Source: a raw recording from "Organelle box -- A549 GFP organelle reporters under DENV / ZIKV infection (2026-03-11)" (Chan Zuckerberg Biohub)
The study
Live human lung adenocarcinoma A549 cells, each well carrying one GFP-tagged organelle marker, were imaged in 3D every 6 h on a spinning-disk confocal: two uninfected wells, one given dengue virus and one given Zika virus. The collection allows organelle markers to be compared across these conditions.

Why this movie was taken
It is one of 9 fields from the Zika well (D3) with this marker; the field was not chosen for what it shows and may be uneventful. Left: GFP-tagged PNPLA2, a marker for lipid droplets, as a maximum projection that may not span the full cell depth; gamma 0.7, fixed contrast, brightest parts can saturate. Right: label-free phase of the same field, one plane, reconstructed from brightfield. Four frames, at 0, 6, 12 and 18 h after the first; 0.353 µm per pixel. Filming began a few hours after virus was added; the exact delay and dose are not given. No channel shows which cells are infected. Cells can move, divide or detach unseen between frames. Bleaching, drift and focus are uncorrected. Fields of one well may overlap and are not independent replicates.

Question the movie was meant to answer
Do the PNPLA2-GFP signal, and cell shape and number, change over 18 h in a Zika-exposed well, and if so how, compared with uninfected and dengue wells?

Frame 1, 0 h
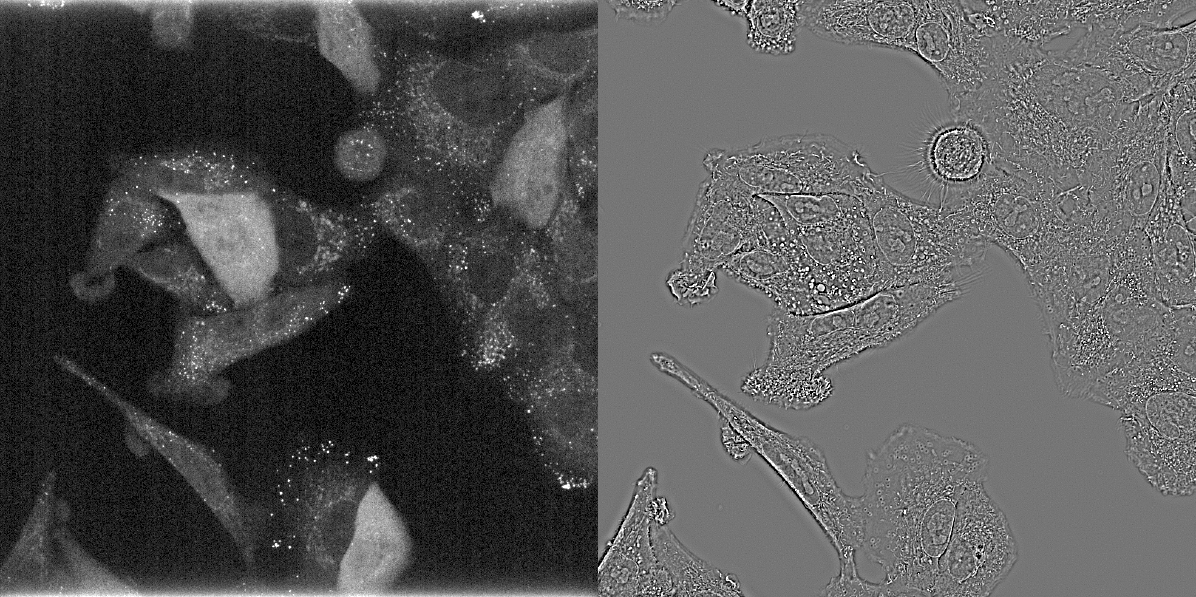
These A549 lung carcinoma cells store spare fatty acids as triglyceride in lipid droplets, and PNPLA2 (ATGL) sits on the droplet surface, where it makes the first cut that releases them. From other work, ABHD5 activates the lipase and G0S2 restrains it, and the freed fatty acids feed mitochondria and membrane synthesis. Flaviviruses replicate on remodelled ER and draw on these stores: dengue capsid binds droplets (PMC2760139) and infection can trigger lipophagy (PMC10171163), while in neural cells Zika instead lowers ATGL and droplets accumulate (PMC9992922). The experiment asks whether this droplet-associated pool, or the cells themselves, change as infection could be advancing.

A few hours after exposure, most cells look healthy, spread in a sheet and a smaller island with intact nuclei and clear margins. Many carry PNPLA2 as small puncta, clustered beside the nucleus or scattered toward the edge, probably lipase on droplets. A few cells instead hold it at high, diffuse levels across cytoplasm and nucleus with few distinct puncta. They include the wedge-shaped cell in the island, which already appears to have two nuclei. Higher expression or freed GFP could explain the haze, which could itself hide puncta; tagged ATGL is mostly cytoplasmic in hepatoma cells too (PMC7316345). One cell has rounded up on retraction fibres, perhaps for mitosis, and several cells bear ruffled or blebby lobes. None of this variation can yet be assigned to Zika.

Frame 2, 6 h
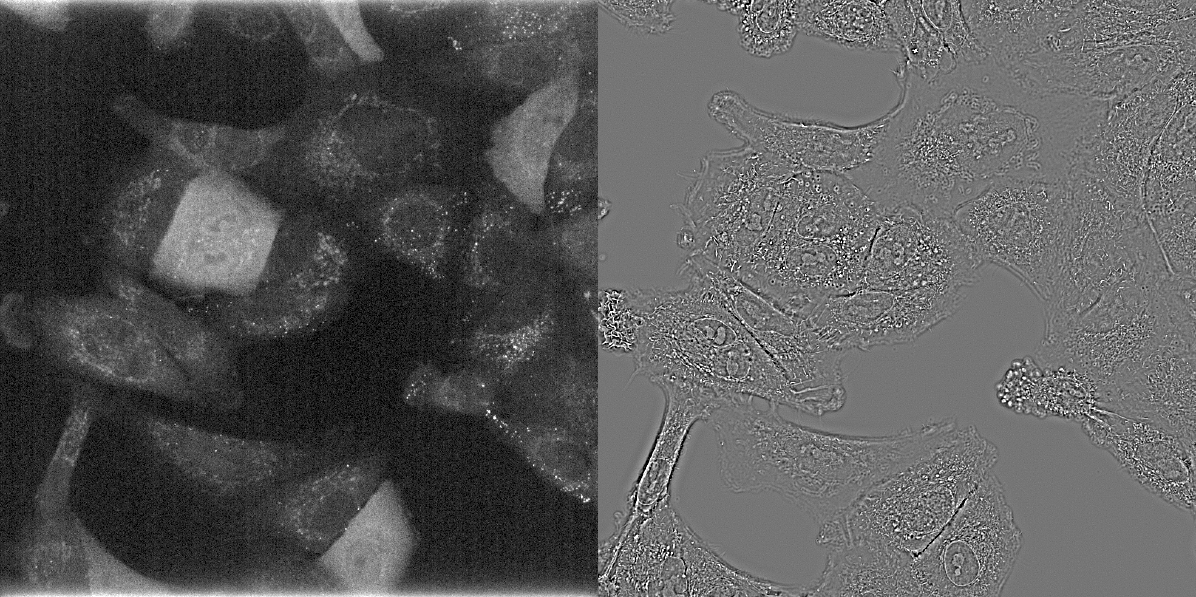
The cells have stayed motile and adherent while their lipase pattern has shifted: over 6 h they migrated and re-spread, partly filling the gap between island and sheet, so that cell cover rose from about 63% to 77% of the field. The rounded cell is gone, and flat cells now lie near its former site; it may have divided or simply re-spread, but that was not filmed.

PNPLA2 has lost many of its sharp, bright puncta, which fall by about half in the field and further per area of cell, leaving more faint grains and mesh around nuclei. The change reaches both the island and the sheet, although some sheet cells keep bright clusters. Droplets could be shrinking as fat is burned or engulfed by autophagy, with lipase returning to cytosol or ER. The typical cell signal has not fallen, and the puncta that remain are as narrow as before, so neither bleaching nor simple blur explains this easily. Lipase leaving droplets, or droplets moving out of the projected depth, would look the same as droplet loss.

The strongly diffuse island cell persists, changed in shape, with two nuclei and about as few puncta above its haze as before. Granular, blebby lobes remain but are not clearly more common, and widespread cell death is not evident.

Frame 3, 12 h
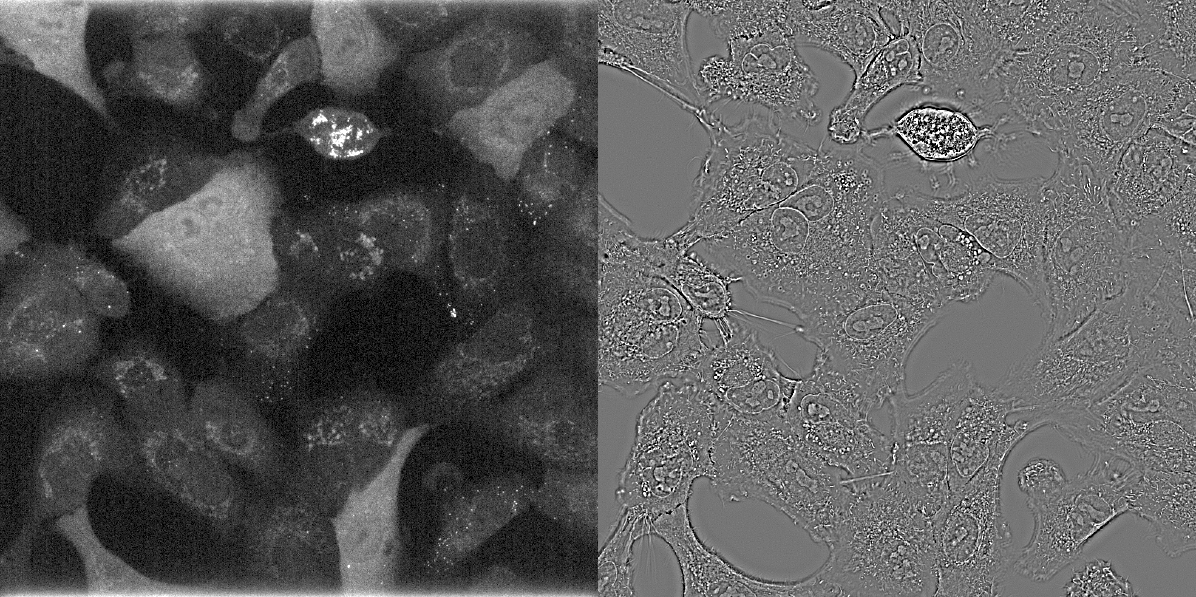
The cells keep spreading and packing together, closing much of the open space around the former island until they cover about 92% of the field, so most remain motile and adherent. More cell bodies now occupy the field, but division and arrivals from outside cannot be separated at 6 h spacing.

One cell has contracted into a dense, granular spindle about 25 µm long held by thin tethers, with PNPLA2 packed into saturated clumps far brighter than its neighbours' puncta. Contraction thickens a cell and piles droplets together, yet so strong a signal probably also reflects more or clustered lipase, or autofluorescence from a dying cell. Stress or early death fits the granular body better than mitosis, with no chromosome plate discernible. Zika could cause this, but so could ordinary culture death.

Elsewhere, PNPLA2 still forms clusters beside nuclei. Leaving out the dense cell, bright puncta are only modestly fewer than at 6 h, so most of their loss fell in the first interval and has since slowed rather than reversed. The diffuse cell has spread about a fifth wider, its two nuclei still distinct; its haze is dimmer per area but not in total, as thinning alone would produce, so bleaching need not be invoked.

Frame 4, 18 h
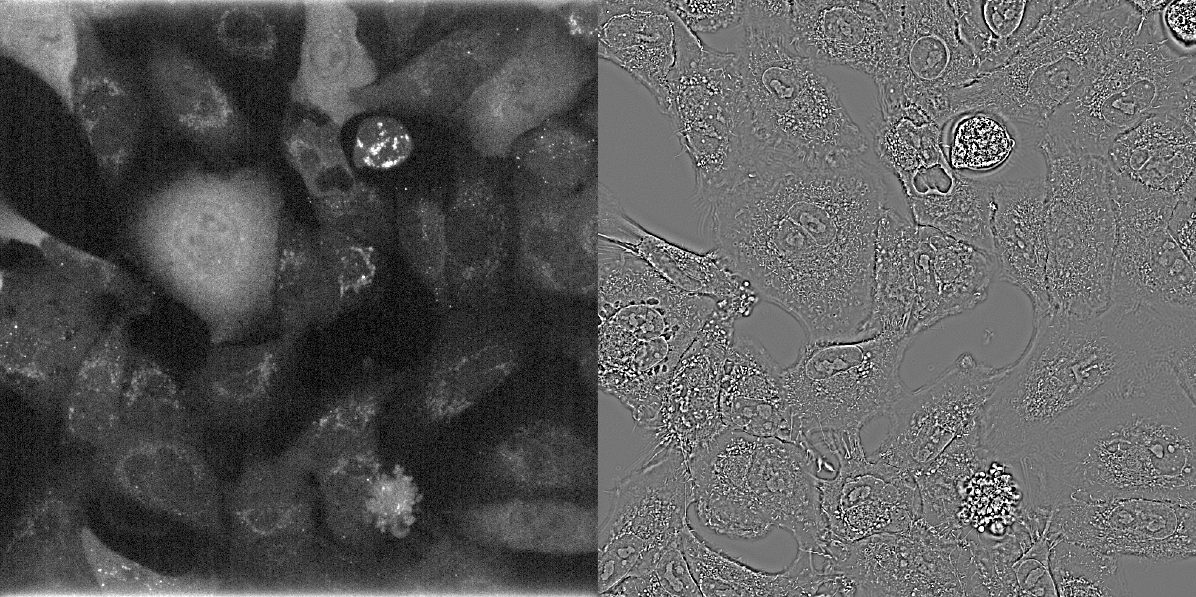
Death-like changes now appear in single cells while most of the sheet stays spread and attached. The cell with PNPLA2 clumps has probably gone from tethered spindle to sphere without fragmenting, its saturated clumps occupying about half their earlier area. Staying contracted and clumped at both time points argues further against ordinary mitosis, though not against arrest or slow death.

Lower in the sheet, a cell has broken into a cluster of blebs filled with mostly diffuse PNPLA2. It is probably the strongly diffuse cell that was spread there 6 h earlier: that cell is gone, and the blebs lie about 15 µm from its nucleus with a similar signal level. This looks apoptotic, as when actomyosin contraction pushes out the membrane. Beside the sphere, a cell holds a smooth, lobed, PNPLA2-poor space, probably a vacuole, and at the margin of the sheet a binucleate cell has gained a ring of small vacuoles hugging its nuclei, barely present at 12 h. In other work Zika drives ER-derived vacuolation and paraptosis-like death (PMC6971992), but macropinocytosis or culture stress remain possible. Wild-type A549 cells resist Zika-induced apoptosis through RIG-I and interferon (PMC7349056), so widespread early killing need not be expected.

Elsewhere, PNPLA2 still gathers beside nuclei and the binucleate diffuse cell of the island survives, but bright puncta remain sparse, well below their 0 h density. Linking these few deaths to Zika needs infection labelling and comparison with the uninfected and dengue wells.

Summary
PNPLA2 (ATGL) begins releasing fatty acids from triglyceride at the lipid-droplet surface, supplying mitochondria and membranes. From other work, flaviviruses remodel ER and can draw on this supply.

At 0 h, most cells were spread, with PNPLA2 puncta near nuclei or scattered toward edges; a few held diffuse signal through cytoplasm and nucleus. By 6 h, cells had migrated into the gaps and bright puncta had fallen by about half, leaving fainter grains and mesh. At 12 h, the sheet had closed much of the open space, perinuclear clusters remained, and one contracted spindle carried saturated PNPLA2 clumps. At 18 h, probably the same cell was spherical but intact, a previously spread diffuse cell had probably broken into apoptotic-looking blebs, and two others held probable vacuoles, one large and lobed, one as a ring around two nuclei.

Most cells stayed adherent. The system therefore showed continued spreading and a lasting loss of bright lipase puncta, with isolated, death-like changes. Fat breakdown itself was not measured.

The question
The movie answers this partly. Bright PNPLA2 puncta fall from about 23 to 9, 7 and 5 per 1000 µm² of cell area at 0, 6, 12 and 18 h, mostly in the first 6 h, while the typical cell signal barely changes, so bleaching is a poor explanation. Projection depth, cell replacement and lipase leaving droplets still prevent reading this as droplet loss. Cells cover 63% of the field at 0 h and 95% at 18 h, with more cell bodies in view, but division and immigration cannot be separated. Contraction or blebbing affects few cells (12 and 18 h), and the 0 h rounded cell shows that rounding alone is not a late effect.

In comparison fields, puncta density fell to between a quarter and two-fifths in two other Zika fields and to a quarter in one dengue field, more slowly at first in dengue. It halved in one uninfected field and held steady in another. Part of the fall may thus belong to culture or crowding, and any excess is not specific to Zika. Spreading occurred in every well. Blebbed bodies lay within all three Zika fields and the dengue field at 18 h but not clearly within the two uninfected ones, and one other Zika field also had a strongly vacuolated cell. With so few fields and no infection label, this suggests but does not show a viral effect.

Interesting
1. PNPLA2 loses most of its bright puncta within 6 h, leaving perinuclear clusters and mesh. Droplets may shrink, or lipase may return to ER or cytosol; any inward movement is less certain. Confidence in the fall is moderate to high, in a viral cause low. Test with a neutral-lipid dye, an ER marker, full-depth imaging, more uninfected fields and viral-antigen staining.

2. The diffuse island cell keeps its pattern for 18 h, appears binucleate from the first frame and clearly so from 6 h. Persistence is fairly certain; the cause is not. High expression, saturated droplet binding or cleaved GFP could explain it, while two nuclei suggest failed cytokinesis or fusion before filming. Test by immunoblot for free GFP, expression sorting and lineage imaging.

3. PNPLA2 clumps persist, in a smaller area, as a spindle apparently becomes a sphere (12–18 h), and two other cells have vacuoles at 18 h. Slow death with merged droplets or lysosomes is possible; Zika-type ER vacuolation (PMC6971992) is a candidate for the second change. Confidence is low. Test with lipid, lysosome and ER markers, an untagged control, caspase reporters and viral-antigen staining.

